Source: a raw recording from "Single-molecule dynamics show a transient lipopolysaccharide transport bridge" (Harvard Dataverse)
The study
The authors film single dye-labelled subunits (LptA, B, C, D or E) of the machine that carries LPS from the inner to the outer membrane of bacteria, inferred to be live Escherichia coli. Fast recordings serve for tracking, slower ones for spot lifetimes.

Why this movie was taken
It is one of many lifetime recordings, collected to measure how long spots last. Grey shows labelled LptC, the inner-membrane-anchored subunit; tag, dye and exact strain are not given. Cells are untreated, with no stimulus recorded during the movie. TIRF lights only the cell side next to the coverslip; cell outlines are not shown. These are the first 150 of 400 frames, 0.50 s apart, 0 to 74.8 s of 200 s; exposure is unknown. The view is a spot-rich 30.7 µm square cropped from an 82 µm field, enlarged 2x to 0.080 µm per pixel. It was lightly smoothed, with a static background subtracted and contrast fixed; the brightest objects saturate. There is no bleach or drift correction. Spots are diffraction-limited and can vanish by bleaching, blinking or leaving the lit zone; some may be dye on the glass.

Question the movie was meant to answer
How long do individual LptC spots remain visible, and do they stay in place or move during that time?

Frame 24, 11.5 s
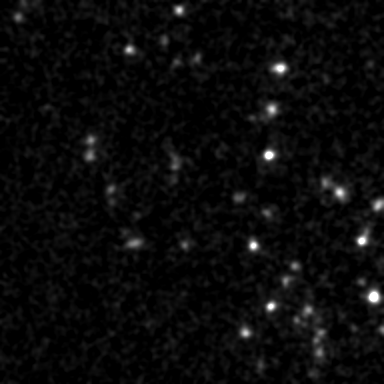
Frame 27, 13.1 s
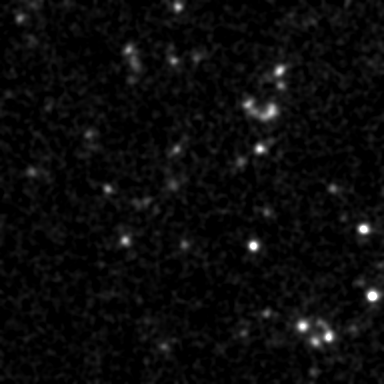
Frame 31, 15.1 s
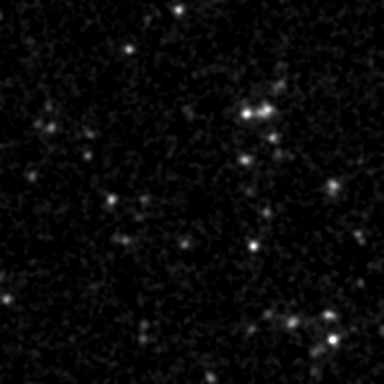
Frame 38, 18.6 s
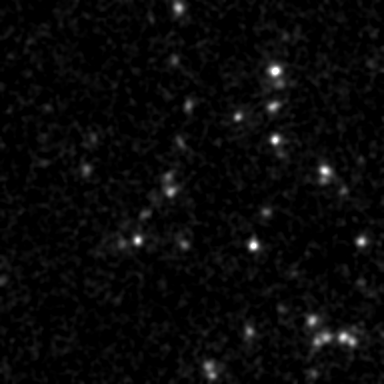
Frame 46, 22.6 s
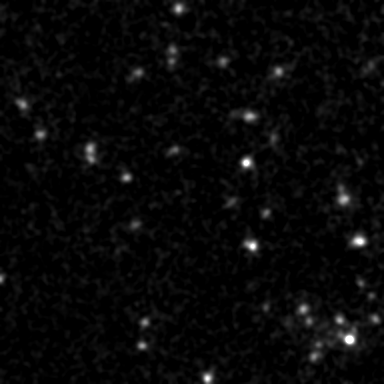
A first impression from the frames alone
Two fixed stations in one cell take turns holding LptC: when A empties, the same point B is held, twice in 75 s. The notes treat the molecule seen at 12.0-14.6 s and the 'new LptC' from 58.7 s as unrelated. On the sheets both lie at nearly the same point: B at 12.6 s and B at 59.7-74.8 s differ by about 0.15 µm, and the 10.5 s spot is also there. A is held at 0-11.5 and 16.6-57.2 s. B is held at about 12-14.6 s and again from 58.7 s. Elongated signals on the line from A toward B appear at 11.5, 42.7, 44.7, 48.2 and 57.2 s. A and B are both filled at 10.5 and 65.3-65.8 s, and a dim signal is back at A at 74.8 s, so this is not one molecule strictly shuttling. Inference: the cell may have two slow docking complexes (LptD/E with LptA, or LptB2FG) that outlast any one LptC, so LptC is exchanged while the partner stays. The alternative is two glass-bound or blinking dyes that happen to complement each other.

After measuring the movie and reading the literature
Two protein spots alternate once, not by turns
In one bacterium a bright clump of a lipopolysaccharide-transport protein went dark twice while a spot lit up about 1.2 micrometres away, but that spot was held in place in only one of the two cases and wandered in the other, so two docking stations taking turns are not shown.

First, what the claim needs and lacks. Turn-taking needs B held in each gap of A: it was held in 1 of 2. It needs more switching than chance: p is 0.025-0.113 for two hand-picked events. It needs a partner at each site and a cell-free control: neither can be tested here.

LptC is the inner-membrane-anchored piece of the LPS-transport bridge. The first reader proposed two docking stations in one cell, with LptC held at B whenever A empties.

A's emptying is real. It is lit for 24 frames, dark for nine (4.5 s), and lit again until frame 115, at the same point within about 20 nm. A long B dwell from frame 118, about 1.2 um away, is real too, with a median step of 16 nm.

During A's first gap the B spot was 0.15-0.59 um from the later B position and moving, while static references moved a fraction of a pixel. It matched later B to 30-40 nm only in frames 22-23, when A was still lit. Other mobile spots cross the same stretch. So there is one held B dwell, not two.

A is more than one spot's worth of dye. It rises to about four times the B level, and a calibration shows clipping lowers such values rather than raising them. Unresolved neighbours near the cell end may add to it.

Whole-movie anticorrelation (-0.46) comes from one change of state and is absent within either block. Counting against independence, both A losses coincide with a B-region spot of similar brightness, so a relocation from A toward B stays possible.

Hand-over to a neighbour was above chance in 0 of 5 other movies, of which two LptC movies had 97% power. Relighting in place occurs in 12 of 679 dwells there, LptB and LptA included; this is above the shuffled means in most movies but within the shuffled range in each.

The processing could contribute: TIRF flattens a curved cell end, smoothing merges close spots, contrast clips A, the crop cuts the cell strip at the edge, and only 150 of 400 frames are shown. None of these makes a spot go dark for 4.5 s while references stay lit.

Seen: one clump that empties and relights in place, and one held dwell near by. Untested: why. The nearest work opened, on flagellar basal bodies, already has a lasting platform with an exchanging partner. The source paper's title reports a transient bridge, but its text could not be read.

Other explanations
(1) Material leaves A and relocates toward B (about 22%). For: similar brightness across both changes, timing within about one frame. Against: a ~230 spot was already near B in f22-23 and a ~100 mobile spot in f114-115; the late dwell settles at ~265; the total drops 674 to 450 at f24-25, though 204 of the 674 is a spot at the far end of the strip. A jump of about 1 um in one frame cannot be followed.
(2) Two persistent docking complexes filled in turn, the reader's idea (about 5%). For: A relit within 20 nm; f22-23 within 40 nm of late B. Against: B is held in only 1 of 2 gaps; A holds more than one spot's worth; A and B are lit together at f22-23 and f131-133; no hand-over excess in five other movies.
(3) Blinking or glass-bound dye (about 12%). For: A relights in place; relighting also occurs for LptB and LptA; no cell-free control. Against: A reaches about four B levels, early B moves, both lie on the cell strip. A blinking multi-dye clump at A is not excluded.
(4) Focus, laser or drift artefact (about 1%): references stay lit and move less than about 0.5 px.

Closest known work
Nearest opened: PMC12153297 (passages). B. subtilis flagellar basal bodies are mostly stationary and FliM does not exchange, while EpsE recovers after bleaching. Same: a lasting platform with an exchanging partner. Different: machine, organism, FRAP not single molecules, no two-site alternation. Left as new after it: one LptC spot relit in place, unexplained; nothing on turn-taking.
Source paper PMC10842706: tried, not available; title only.
PMC8727689 (opened, passages): bulk stability of Lpt proteins, no sites or dwell times.
PMC10794137 (opened, passages): describes the LptF-C-A-D bridge structurally; no occupancy data.
PMC13742822 (opened, 1,786 characters, no match) and PMC12738788 (opened, nothing relevant): Lpt structures.
PMC11912417 (not opened; title and abstract opening): immobile LPS and outer-membrane proteins, relevant to an outer-membrane anchor; not LptC.
No paper on paired Lpt sites turned up in this open search.

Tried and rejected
A first peak detector failed on clipped spots and was replaced by joint fits that ignore clipped pixels; a few of those diverge or split A in two and were not used for positions. The first site-reuse test gave an excess in every movie but split A's dwell into fragments. A stricter version with a dark gap of at least 9 frames missed A's own gap and had no null; the version with at least 5 dark frames finds A and has a null, and its counts are above the shuffled mean in 5 of 6 movies but never above the shuffled maximum. The whole-movie anticorrelation was rejected because it vanishes within each block.

